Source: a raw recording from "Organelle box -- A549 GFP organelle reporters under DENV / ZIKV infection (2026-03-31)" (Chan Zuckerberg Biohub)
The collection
Live A549 human lung adenocarcinoma cells, each well carrying one GFP-tagged organelle marker, were imaged in 3D every 6 h on a spinning-disk confocal, uninfected or after adding Dengue or Zika virus. For this marker there are 9 Zika fields (well D3), 9 Dengue fields (C3) and 17 uninfected fields (A3, B3). Fields of one well may overlap and are not independent replicates.

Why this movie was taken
It is one Zika-condition field from well D3, not chosen for what it shows. Left panel: GFP-tagged EEA1, a marker for early endosomes, as a maximum projection that may not span the cells' whole depth (gamma 0.7, fixed contrast; the brightest parts can saturate). Right panel: label-free phase of the same field, one plane. Scale 0.352 µm per pixel. Four frames, at 0, 6, 12 and 18 h after the first; filming began a few hours after virus was added, dose not given. No channel reports which cells are infected. Cells can move, divide or detach unseen between frames. Bleaching, drift and focus are uncorrected.

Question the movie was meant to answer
In a well given Zika virus, do the EEA1 signal and the cells' number, shape or arrangement change over 18 h, and if so how, or do they stay much the same?

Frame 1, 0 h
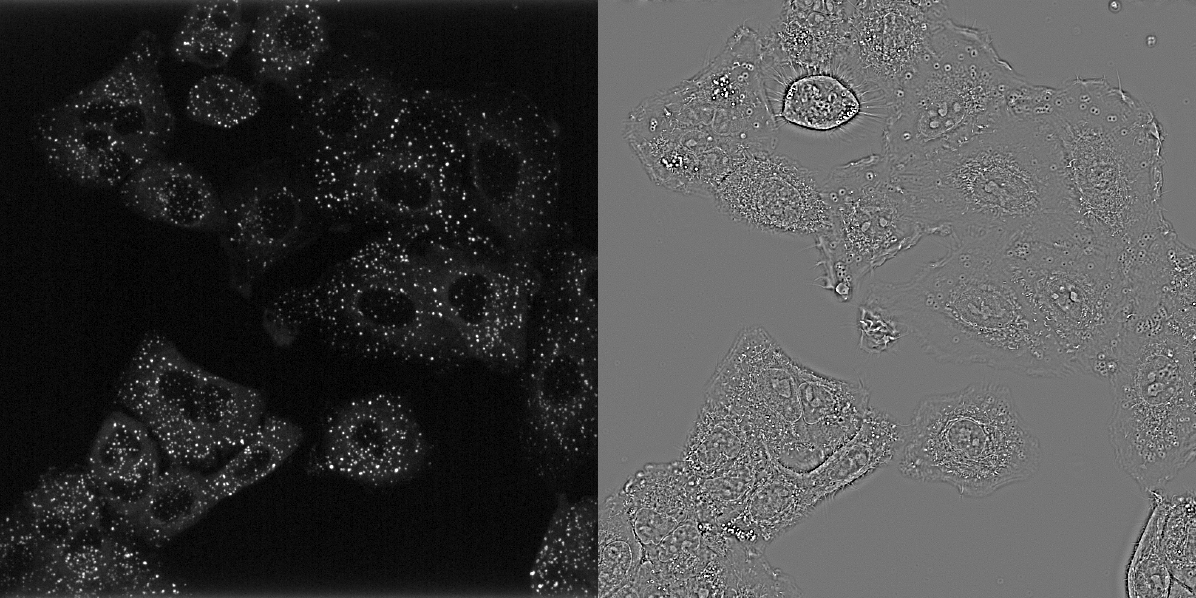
The A549 cells are sorting endocytosed cargo through many separate early endosomes, which EEA1-GFP shows as roughly a hundred resolved puncta in a well-spread cell. EEA1 is a long coiled-coil tether that Rab5 and the lipid PI3P recruit from the cytosol, and it helps incoming vesicles dock and fuse. The dim haze is probably the unbound cytosolic pool. It leaves the nuclei dark, and the puncta seen over some nuclei probably lie above or below them, since this is a projection.

In Vero cells, Zika enters by clathrin-mediated endocytosis, meets EEA1 within 2-10 minutes and fuses in acidified late endosomes (PMC6500006); it then replicates on remodelled ER. Filming began hours after virus was added, so the first wave of entry is probably largely over. The series therefore tests whether later infection alters endosomes or kills cells, though nothing here marks which cells are infected.

At this point the cells look mostly healthy: they are flat, with intact nuclei, and grouped in islands with open substrate between them. A few already carry tight clusters of refractile granules. Puncta are dispersed, without obviously swollen endosomes, and haze and punctum brightness differ between cells. One rounded cell near the top is held by radiating retraction fibres and keeps its puncta. It is probably entering mitosis, but rounding from stress or early detachment is possible.

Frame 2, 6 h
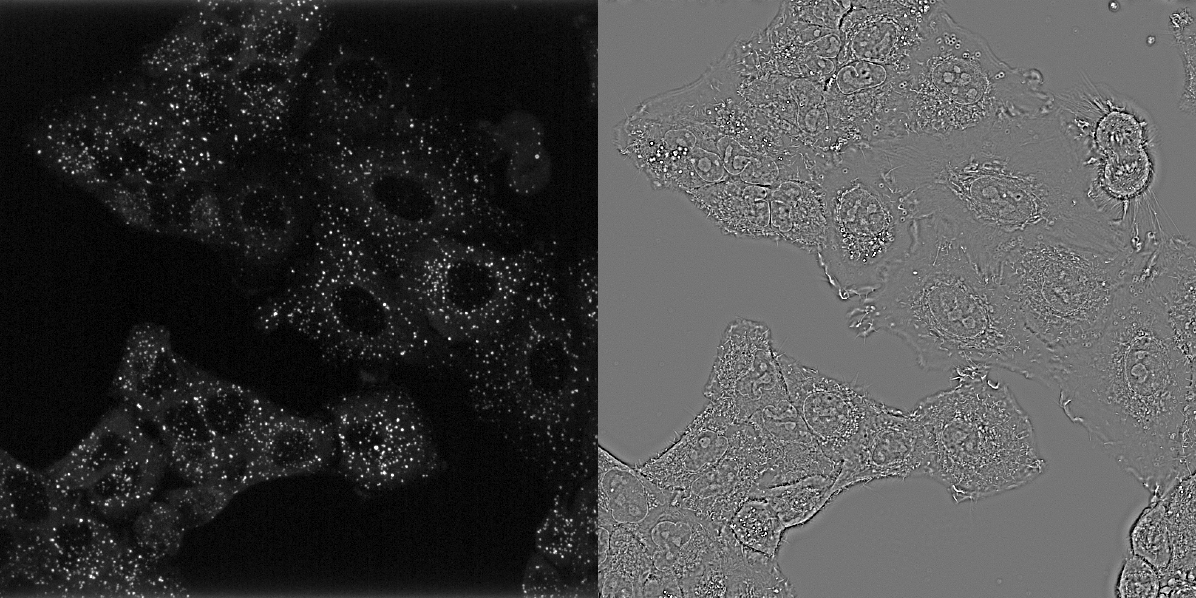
The A549 cells are still growing and moving, with no sign of general Zika-induced cell death. At the upper right, a rounded cell held by retraction fibres is splitting in two. Its furrow is only partly closed and each half holds a banded mass that looks like condensed chromosomes, which fits anaphase to early cytokinesis. Its EEA1 is mostly haze with few puncta, unlike the rounded cell at 0 h. Division need not have released EEA1: only 10-19% of the signal here is in puncta, but the flat cell there before, its probable parent, already had about 14%, against 37% in the 0 h rounded cell. Tall cells may also extend beyond the imaged depth.

The rounded cell from 0 h is gone and flat cells fill its place. That fits division and respreading, with neighbours spreading in, though unseen detachment remains possible. Below, the lone cell has joined the lower island, probably by migration on both sides.

EEA1 still marks many separate small endosomes, so Rab5 and PI3P recruitment probably persists. One cell in the central group now concentrates puncta within a few micrometres of its nucleus, where they were evenly spread at 0 h, but its neighbours keep theirs dispersed, so this is not a shared response and cannot be attributed to infection.

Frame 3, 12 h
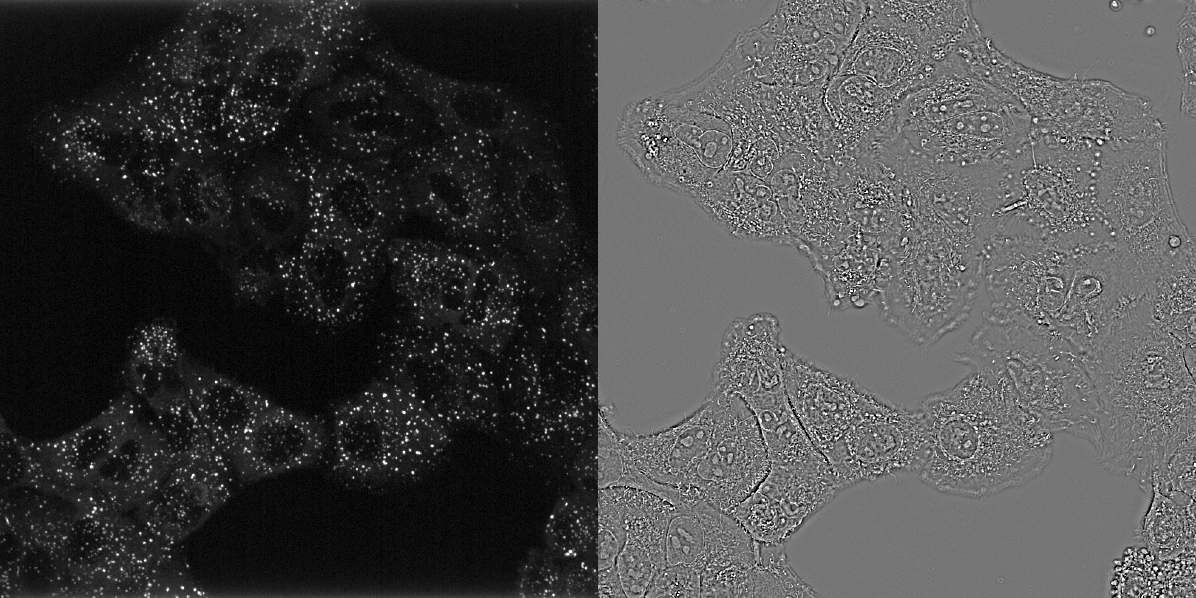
The A549 population is still proliferating and spreading. The dividing pair has gone, and two flat cells occupy its place, most likely the daughters after cytokinesis and respreading. Their EEA1 is dim, with about 13-14% of the signal in puncta, as in the probable parent, so they seem to have inherited a low level of endosomal EEA1-GFP rather than recovered from a mitotic loss.

In the central group, more and smaller cells crowd the space held by a few broad ones, which fits unseen divisions plus migration. The cell with perinuclear puncta is replaced by two closely apposed nuclei with puncta around both: probably new daughters, though binucleation is possible. Its clustering has not spread to neighbours. A thin cell now bridges the upper and lower islands, touching the once-lone cell.

At the lower-right edge, coarse, refractile beads now surround one cell's nucleus and bulge at its margin; a few already lay beside it at 6 h. Uninfected cells of the same series show similar beading from 0 h onward, and one beaded isolated cell there stays attached for at least 12 h, so beading alone indicates neither infection nor imminent death. Across the field, early endosomes remain small and separate, with no shared Zika-like change.

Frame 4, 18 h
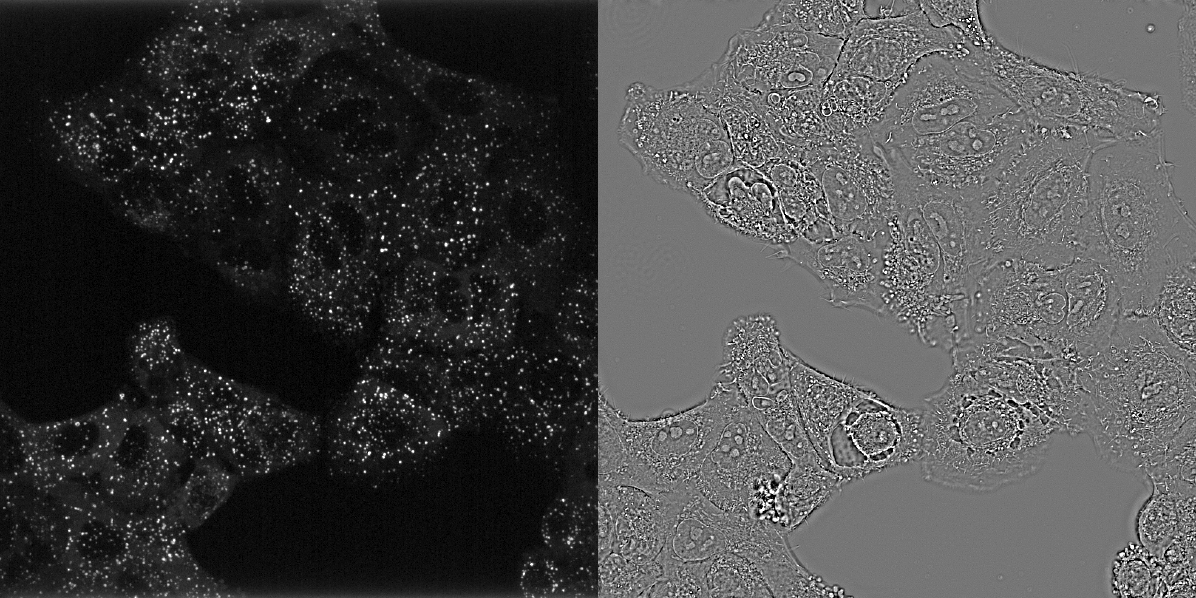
At least four A549 cells have now become vacuolated, the first clear multi-cell change in this field. In phase, a lower-island cell has pockets all round its nucleus, the largest a crescent about 15 by 8 µm, and the once-lone cell that links the islands has a ring of vacuoles, each about 3 µm, around its own. Two adjoining cells at the upper island's edge contain large irregular compartments. In other work, Zika swells ER-derived vacuoles in a paraptosis-like death (PMC6971992), and similar pockets appear in two other Zika fields of this well but not in three uninfected ones, one of them more crowded. Infection is thus a plausible cause, but nothing here marks infected cells. Coarse granules in another lower-island cell are weaker evidence, since uninfected cells show them too.

EEA1 outlines no matching large rims and stays on small, separate puncta. Its haze is excluded from the largest pockets almost as from the nucleus, so these are probably lumens of another compartment rather than swollen early endosomes. In the once-lone cell, bright puncta lie around a broader central region, perhaps displaced by the vacuoles.

The beaded cell at the lower-right edge is still attached, so rapid death is unlikely. Most other cells remain flat, and the islands stay joined. Over 18 h, then, cell structure changes late and locally, while EEA1 organisation largely persists.

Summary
Early endosomes collect internalised cargo, and EEA1, recruited by Rab5 and PI3P, tethers vesicles so that they fuse. Zika uses this route to enter, but filming began after most early entry had probably finished. At 0 h, the A549 cells were mostly flat, with roughly a hundred dispersed EEA1 puncta in a well-spread cell and one rounded, probably mitotic cell. By 6 h, another cell was dividing, with EEA1 mainly as haze, as in its dim probable parent. By 12 h, two flat, dim cells occupied its place, and more, smaller cells crowded the central group, so growth and migration continued and the islands joined. One cell at the lower-right edge became beaded. Between 12 and 18 h, at least four cells in both islands developed vacuoles, some beside or around the nucleus. EEA1 stayed on small, separate puncta throughout, so early endosomes kept their basic organisation while another compartment probably swelled.

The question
The movie answers this partly. EEA1 stays largely the same: punctum density is about 57 per 1000 µm² of cell area at 0 h and 62 at 18 h, typical punctum brightness and size barely change, and three uninfected fields drift by similar amounts. Local rearrangement, such as perinuclear clustering in one cell at 6 h, occurs within that. The cells do change: they divide, spread and join their islands, with cell cover rising from roughly 64% to 74% and no widespread loss. Large vacuoles appear in several cells at 18 h, while most remain flat. Two other Zika fields of this well show similar pockets, one already at 12 h, and three uninfected fields show none comparable, whereas beaded cells occur in both. That favours a link with the Zika condition, but these are few fields, judged by eye from one Zika well and without an infection marker, so the cause is not established.

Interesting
1. The once-lone cell has an ordinary nuclear surround at 12 h but a ring of vacuoles at 18 h. EEA1 outlines no matching ring, so swollen ER is possible, as are late endosomes or macropinosomes, which can vacuolate A549 cells under other treatments (PMC9267113). I am confident of the vacuoles, less of their identity, since projection could hide weak rims. ER, LAMP1 and dextran labelling, with frequent imaging, would test this.

2. Vacuolated cells are scattered among flat neighbours. This could reflect uneven infection or individual stress sensitivity; crowding alone is less likely, because a more crowded uninfected field lacks such vacuoles. Confidence is low to moderate. Staining for Zika NS3 or envelope protein after imaging, with all uninfected fields scored blind, would show whether vacuoles track infection.

3. The dividing cell at 6 h has mostly diffuse EEA1, yet the rounded cell at 0 h keeps puncta. The share of signal in puncta is similarly low in its probable parent and daughters, and dividing pairs in uninfected fields range from hazy to clearly punctate. Low expression therefore explains it better than release of EEA1 at mitosis; confidence is moderate, as the lineage is inferred across 6 h gaps. Full-depth imaging every few minutes, with chromatin and Rab5 or PI3P reporters, would settle this.

